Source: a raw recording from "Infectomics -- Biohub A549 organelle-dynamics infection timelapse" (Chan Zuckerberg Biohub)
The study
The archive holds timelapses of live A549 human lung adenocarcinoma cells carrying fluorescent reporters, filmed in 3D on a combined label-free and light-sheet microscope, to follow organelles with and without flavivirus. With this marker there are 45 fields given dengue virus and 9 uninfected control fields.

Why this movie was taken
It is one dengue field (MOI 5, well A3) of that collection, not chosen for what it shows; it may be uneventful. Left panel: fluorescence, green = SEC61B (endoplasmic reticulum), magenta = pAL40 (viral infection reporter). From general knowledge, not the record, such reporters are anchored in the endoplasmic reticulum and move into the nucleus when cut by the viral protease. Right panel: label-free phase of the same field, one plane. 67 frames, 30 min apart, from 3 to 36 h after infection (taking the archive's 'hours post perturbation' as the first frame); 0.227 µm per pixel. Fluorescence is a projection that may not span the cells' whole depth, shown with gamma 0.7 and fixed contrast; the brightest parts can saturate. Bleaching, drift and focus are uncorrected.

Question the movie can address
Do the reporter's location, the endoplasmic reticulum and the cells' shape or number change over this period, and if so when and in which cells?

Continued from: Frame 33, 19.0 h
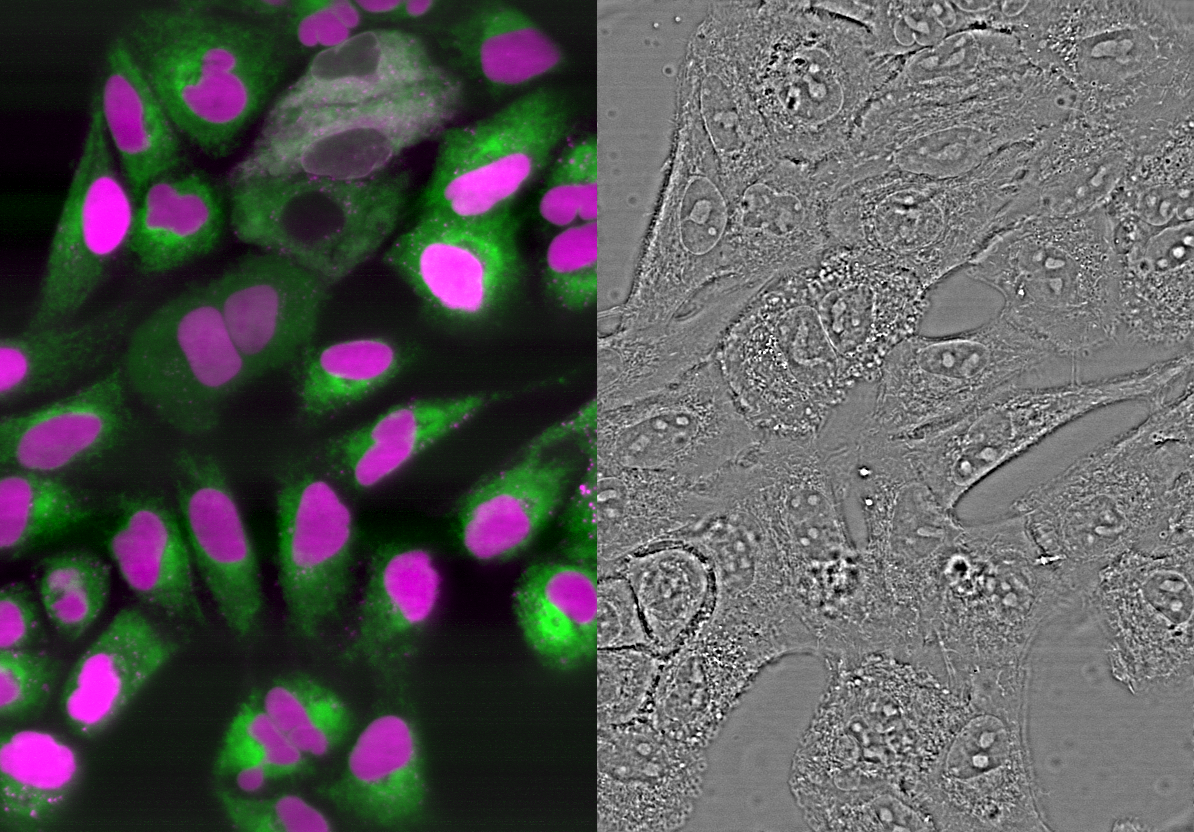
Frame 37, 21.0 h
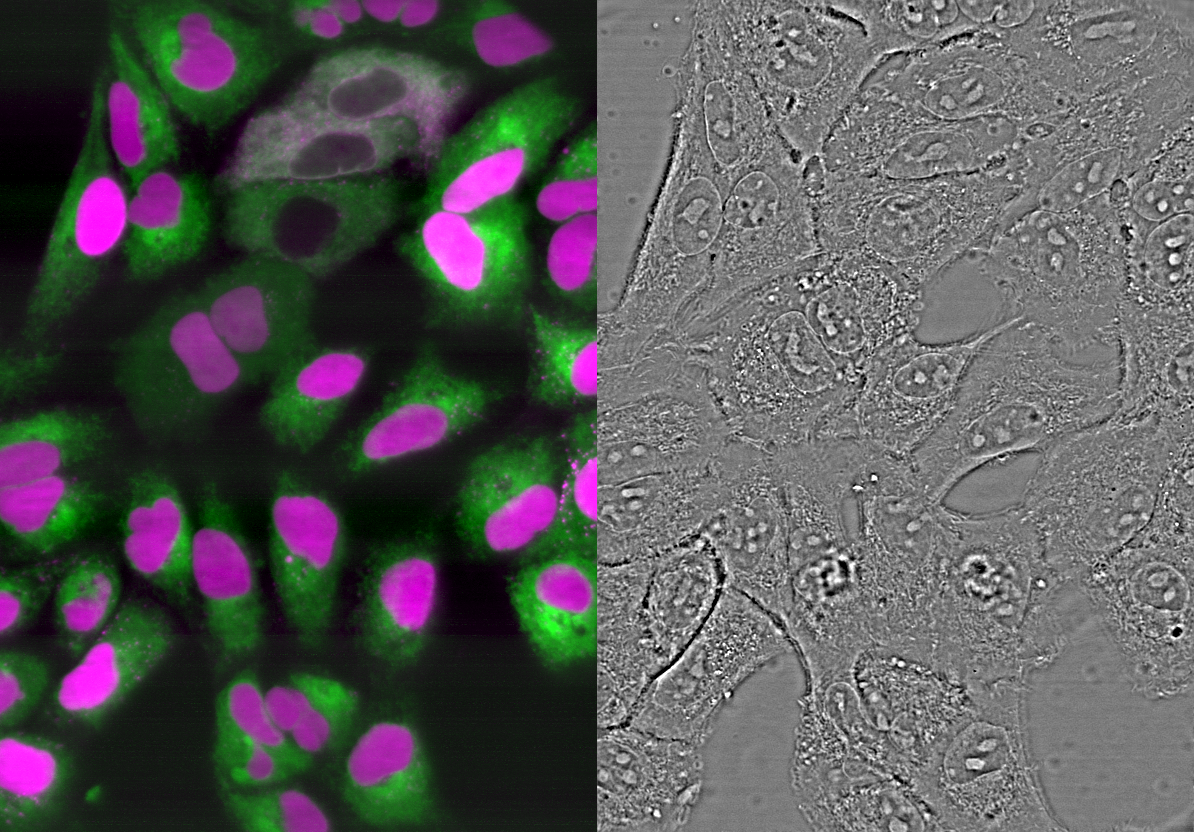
No A549 cell clearly divides or dies over these two hours; cells mostly move and respread while their reporter state holds. Most nuclei keep their pAL40 while the cytoplasm has lost roughly 70% of its 3 h signal, as expected if cleavage and import outpace supply; in two uninfected fields it falls by less than a third. The three upper dark-nucleus cells have not switched even by 21 h. The upper two, sisters from the 12.5 h division, keep four to five times as much cytoplasmic reporter as filled cells, and some extends into an edge with less SEC61B, so not all is necessarily ER-bound there. The lowest holds little reporter anywhere, so its dark nucleus is weaker evidence.

The central elongated cell withdraws its long process, and its notched nucleus relaxes into an oval, probably as cytoskeletal tension falls. The lower-right cell's dense SEC61B patch beside the nucleus loosens as the cell flattens, which fits a shape change better than lasting viral ER remodelling.

The lobed nucleus left by the unclean division stays unevenly filled, favouring separate compartments. The dim pair's nuclei press together without a resolvable ER boundary, though the membrane line between them at 3 h marks two cells.

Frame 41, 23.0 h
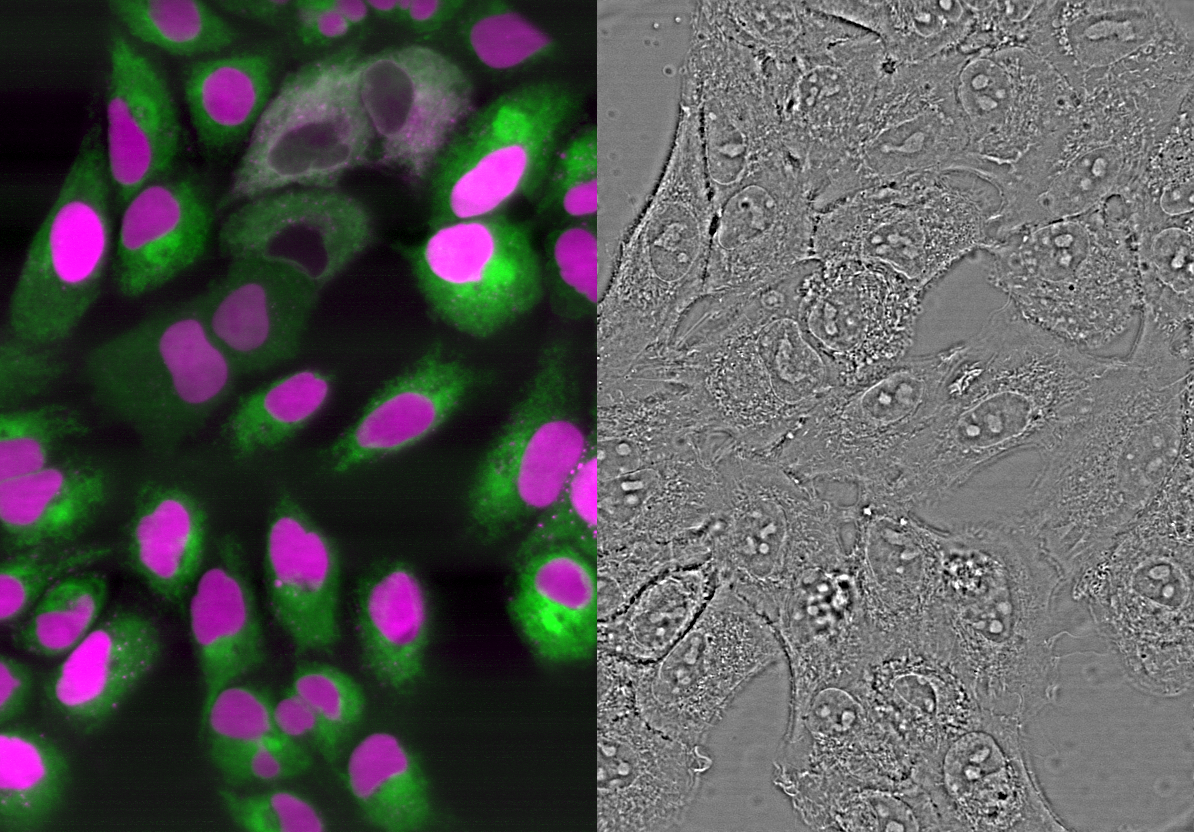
Division resumes in one infected-well lineage, and it repeats the release-and-reimport cycle of pAL40. The upper-left A549 cell still has a lobed, reporter-filled nucleus at 21.5 h. By 22 h it is a round mitotic body with SEC61B gathered to one side and reporter dispersed. By 22.5 h two daughters have already concentrated the reporter in their nuclei, and they have respread by 23 h. So rapid nuclear import, and cycling itself, persist late in the first day, though this does not measure protease cleavage.

The three upper dark-nucleus cells still exclude reporter. The lowest one's nucleus becomes notched as the cell flattens against its neighbour, probably from mechanical deformation, without leaking reporter inward.

In the lower cluster, several separate nuclear bodies remain reporter-filled, so micronucleus-like compartments may keep importing. In phase, one nucleus of the dim pair now sits inside its own granular border, as expected of two adjoining cells. No new death or general ER collapse is evident.

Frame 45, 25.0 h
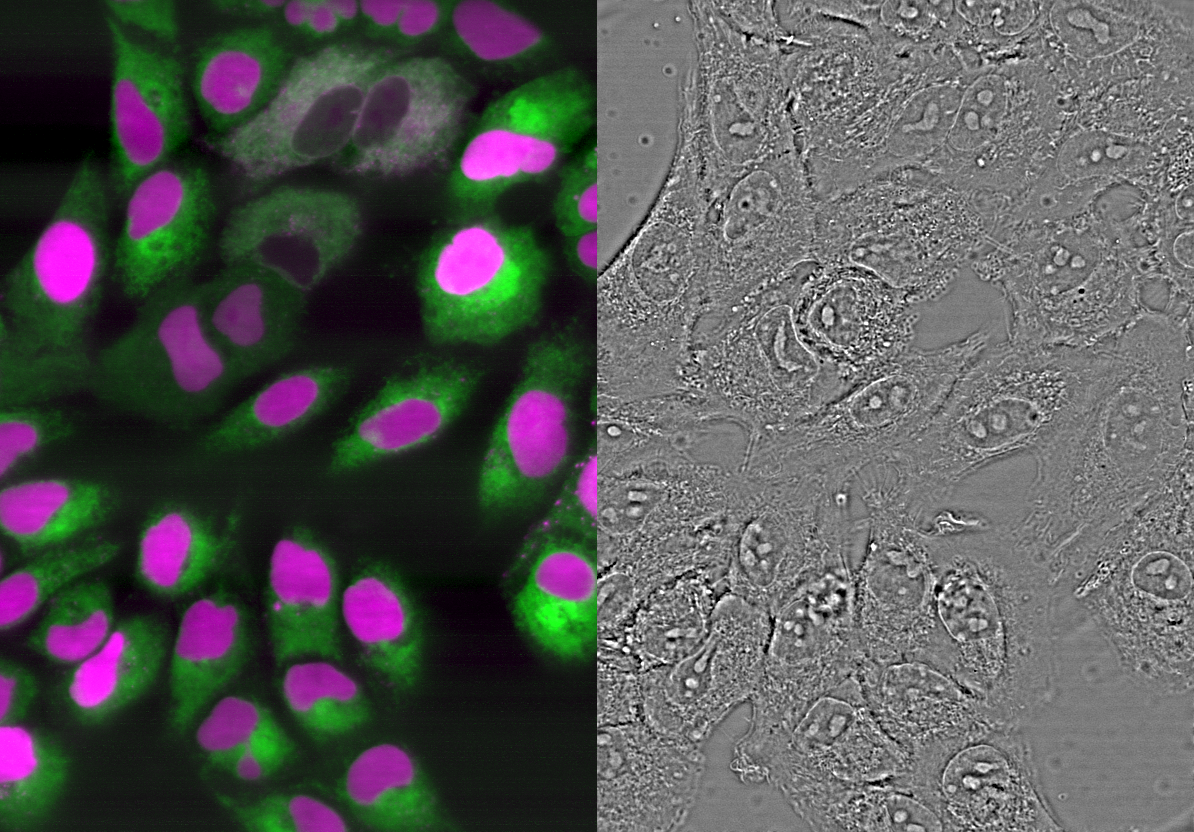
The A549 cells mostly rearrange between 23 and 25 h, with no clear division, death or new reporter switch. The two upper reporter-retaining sisters bring their nuclei face to face across a thin SEC61B-bearing boundary by 23.5 h and hold them there, and all three dark-nucleus cells still keep pAL40 out. Nuclear repositioning, probably cytoskeletal, therefore does not release reporter, and these cells still show no sign of protease activity at 25 h, though the lowest now holds little reporter to release.

In the lower cluster, one body I suggested was micronucleus-like joins its larger neighbour into a single bean-shaped nuclear outline by 24.5–25 h as the cell flattens. It may have been a nuclear lobe, though overlap is possible; another small body nearby stays separate.

In the lower-right cell, ER ringing a compressed nucleus shifts back to one side as the nucleus rounds up, again favouring reversible shape change. The two refractile clusters in phase beside lower nuclei are remains of the sisters that died at about 15–16 h; they move with the living cells, which may have engulfed them.

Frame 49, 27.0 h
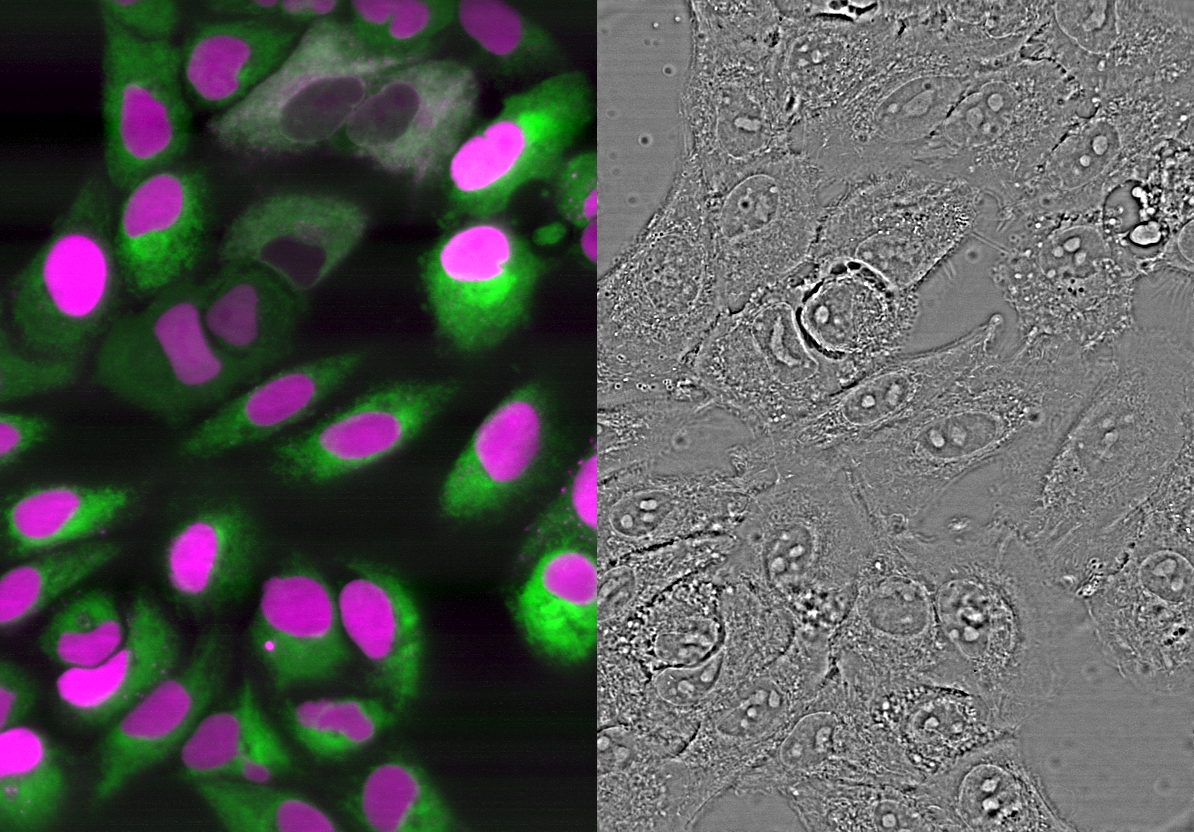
The A549 sheet is becoming more crowded in places, with some cells squeezing or perhaps enclosing neighbours, and none visibly divides. In the dim pair, one cell is now a rounded body with an almost complete sharp border in phase, while its neighbour's nucleus stays bent around it. A similar pair forms at the lower left, where one nucleus bends into a crescent by 26 h. This could be compression, overlap or early entosis; complete enclosure is not shown.

In the lower cluster, a contracting cell's bean-shaped nucleus becomes folded and unevenly filled, but keeps pAL40, so its envelope has not opened as in mitosis. Nearby, a reporter punctum brightens into a compact sphere, perhaps a micronucleus or lysosome.

At the right edge, refractile blebs and SEC61B-bearing fragments suggest another cell is dying by 27 h. The three upper dark-nucleus cells still exclude reporter, without obvious ER collapse.

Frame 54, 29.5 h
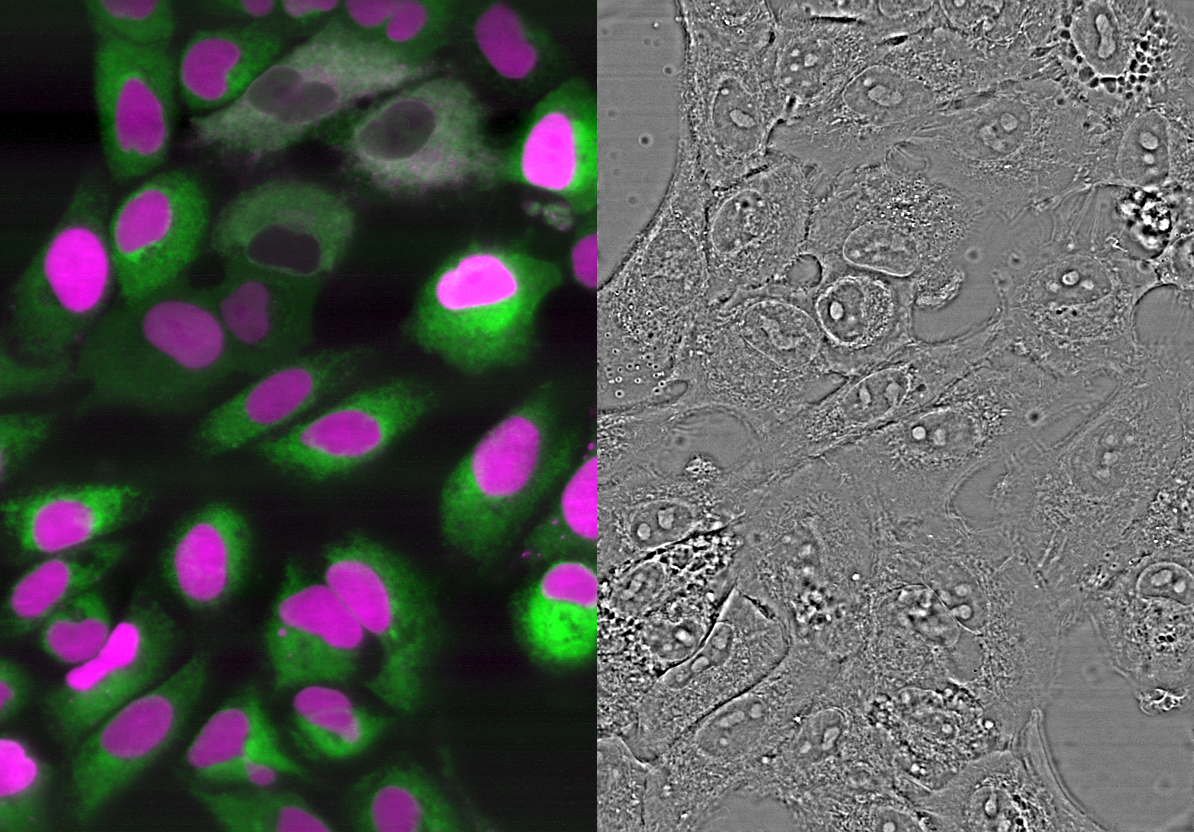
The A549 sheet mostly relieves and redistributes mechanical strain, while the cells' reporter states hold and none visibly divides. In the dim pair, the sharp border around the rounded cell weakens and its neighbour's bent nucleus relaxes to an oval by 29–29.5 h, so compression or overlap now explains them better than progressing entosis. The lower-left crescent nucleus also reopens by 27.5 h, then is drawn into a narrow bar along a sharp cell border beside thickened neighbours. It keeps its pAL40 throughout, so this deformation causes no obvious loss of nuclear containment.

The right-edge cell does die: its reporter-bearing fragment pales, leaving SEC61B-positive vesicular debris by 29.5 h. Infection, crowding or stress could be the cause. At the upper right, large compartments ring one cell's nucleus from about 28.5 h; these may be vacuoles or fluid gaps between overlapping cells, and its nucleus still holds reporter.

The two upper reporter-retaining sisters move apart, yet all three dark nuclei stay dark. Their ER remains continuous. The sisters show no sign of protease activation even at 29.5 h; the lowest cell has too little reporter left to judge well.

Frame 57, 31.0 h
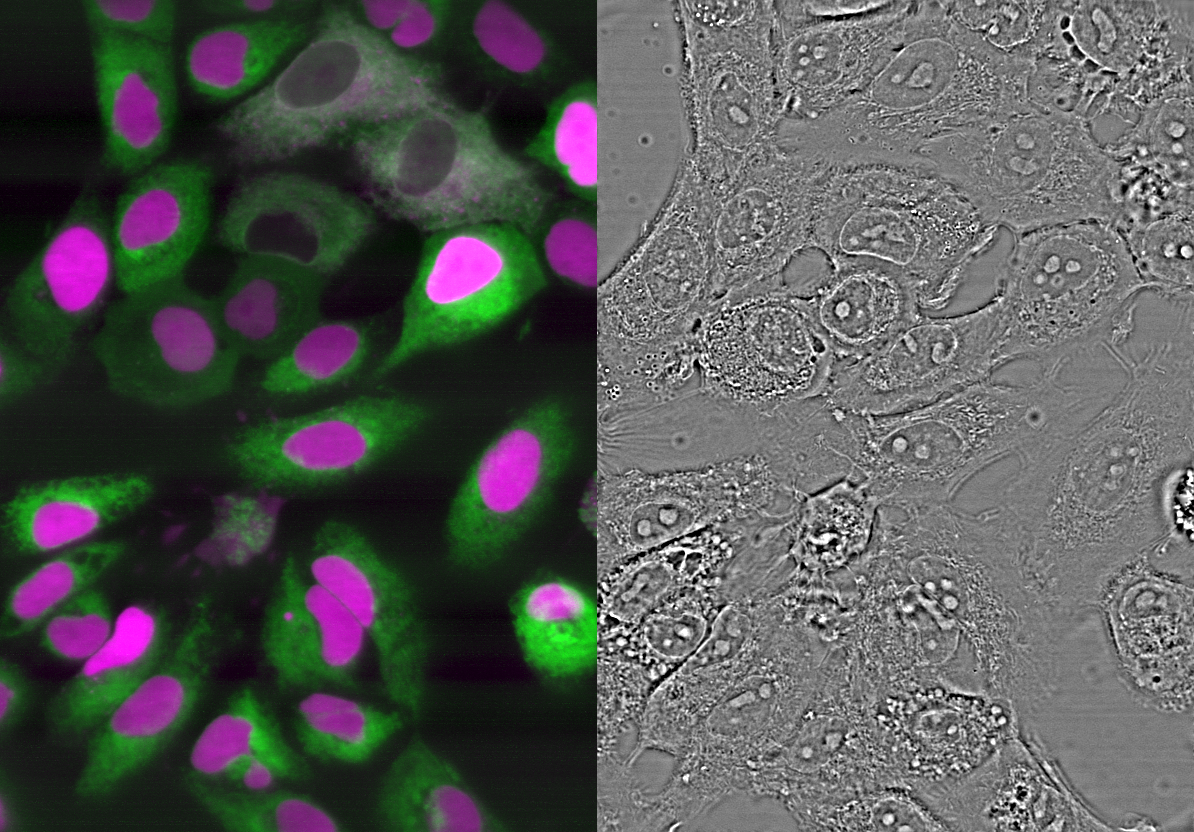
Two A549 cells die within about an hour of each other, and both had reporter-filled nuclei. The lower central cell looks smooth and spread at 29.5 h. By 30 h it has contracted into a blebbing body with SEC61B gathered around a shrunken mass of pAL40. By 30.5 h retraction fibres surround it and most of the reporter signal is gone, leaving mottled ER-bearing debris. Another right-edge cell blebs at 30 h and is fragments soon after. The fast collapse suggests apoptosis, and the reporter loss suggests nuclear breakdown and leakage, perhaps with degradation. Late dengue infection could drive this, but the brightest cells survive, so nuclear reporter level still does not predict death.

The larger cell of the dim pair draws in behind a granular border by 31 h while its nucleus keeps pAL40. Its envelope is therefore still closed; it may be entering mitosis or contracting under stress. The folded nucleus of one upper sister smooths into an oval, yet the three dark nuclei still exclude reporter. Surviving cells show no general ER collapse.

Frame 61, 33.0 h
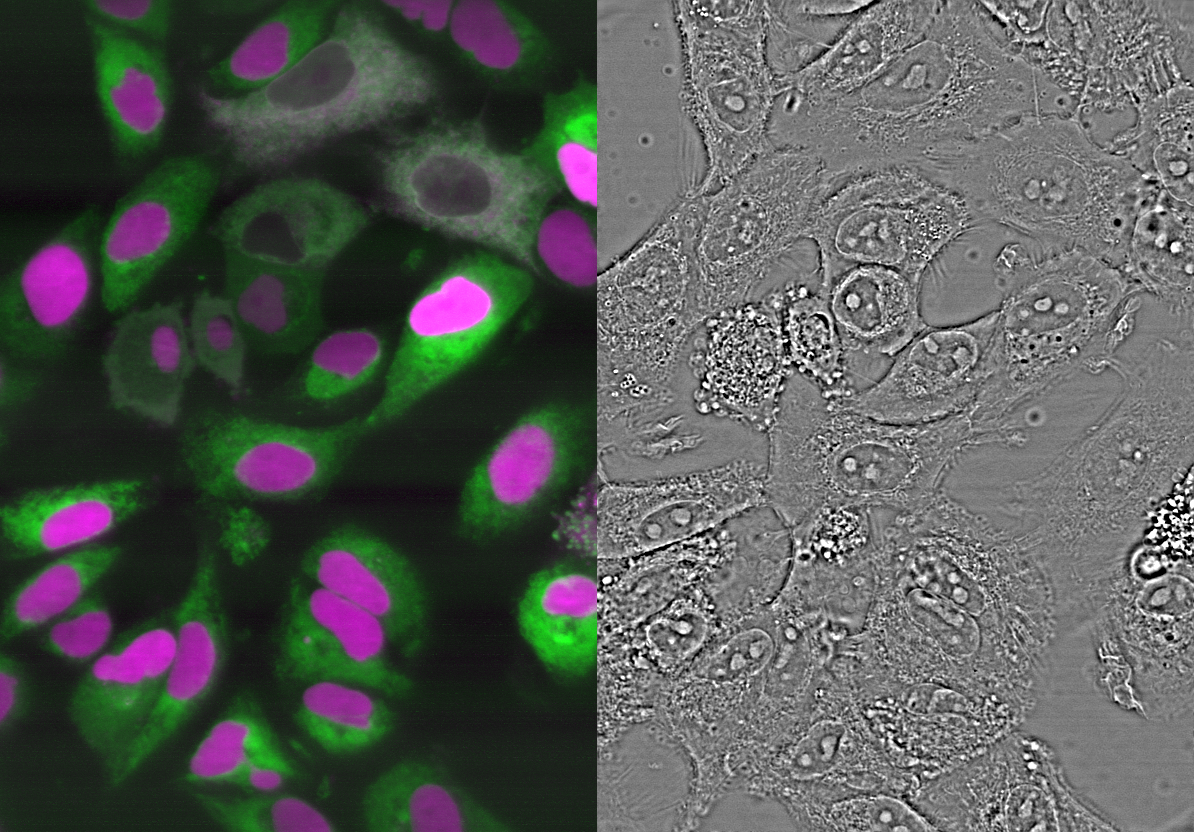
The larger cell of the dim pair divides, at about 32 h. By 31.5 h its nuclear outline is lost and pAL40 is mostly dispersed. It is a smooth sphere at 32 h and two unequal, heavily blebbed bodies by 32.5 h. That blebbing resembles apoptosis, but by 33 h both bodies are respreading, each with reporter concentrated in a small new nucleus, so the envelopes have resealed and import has resumed. Its neighbour stays in interphase. Blebbing probably reflects strong cortical contraction during cytokinesis, and a dividing cell in an uninfected field blebs just as heavily before its daughters respread; the unequal size suggests an off-centre furrow. A549 cells in this dengue-exposed well can therefore still divide at about 32 h.

The lower central dead cell loses its remaining pAL40 by 32.5 h but keeps clumped SEC61B, as if soluble reporter leaks out while membrane-bound ER protein stays in the debris. The three upper dark-nucleus cells still exclude reporter, and surviving cells show no general ER collapse.

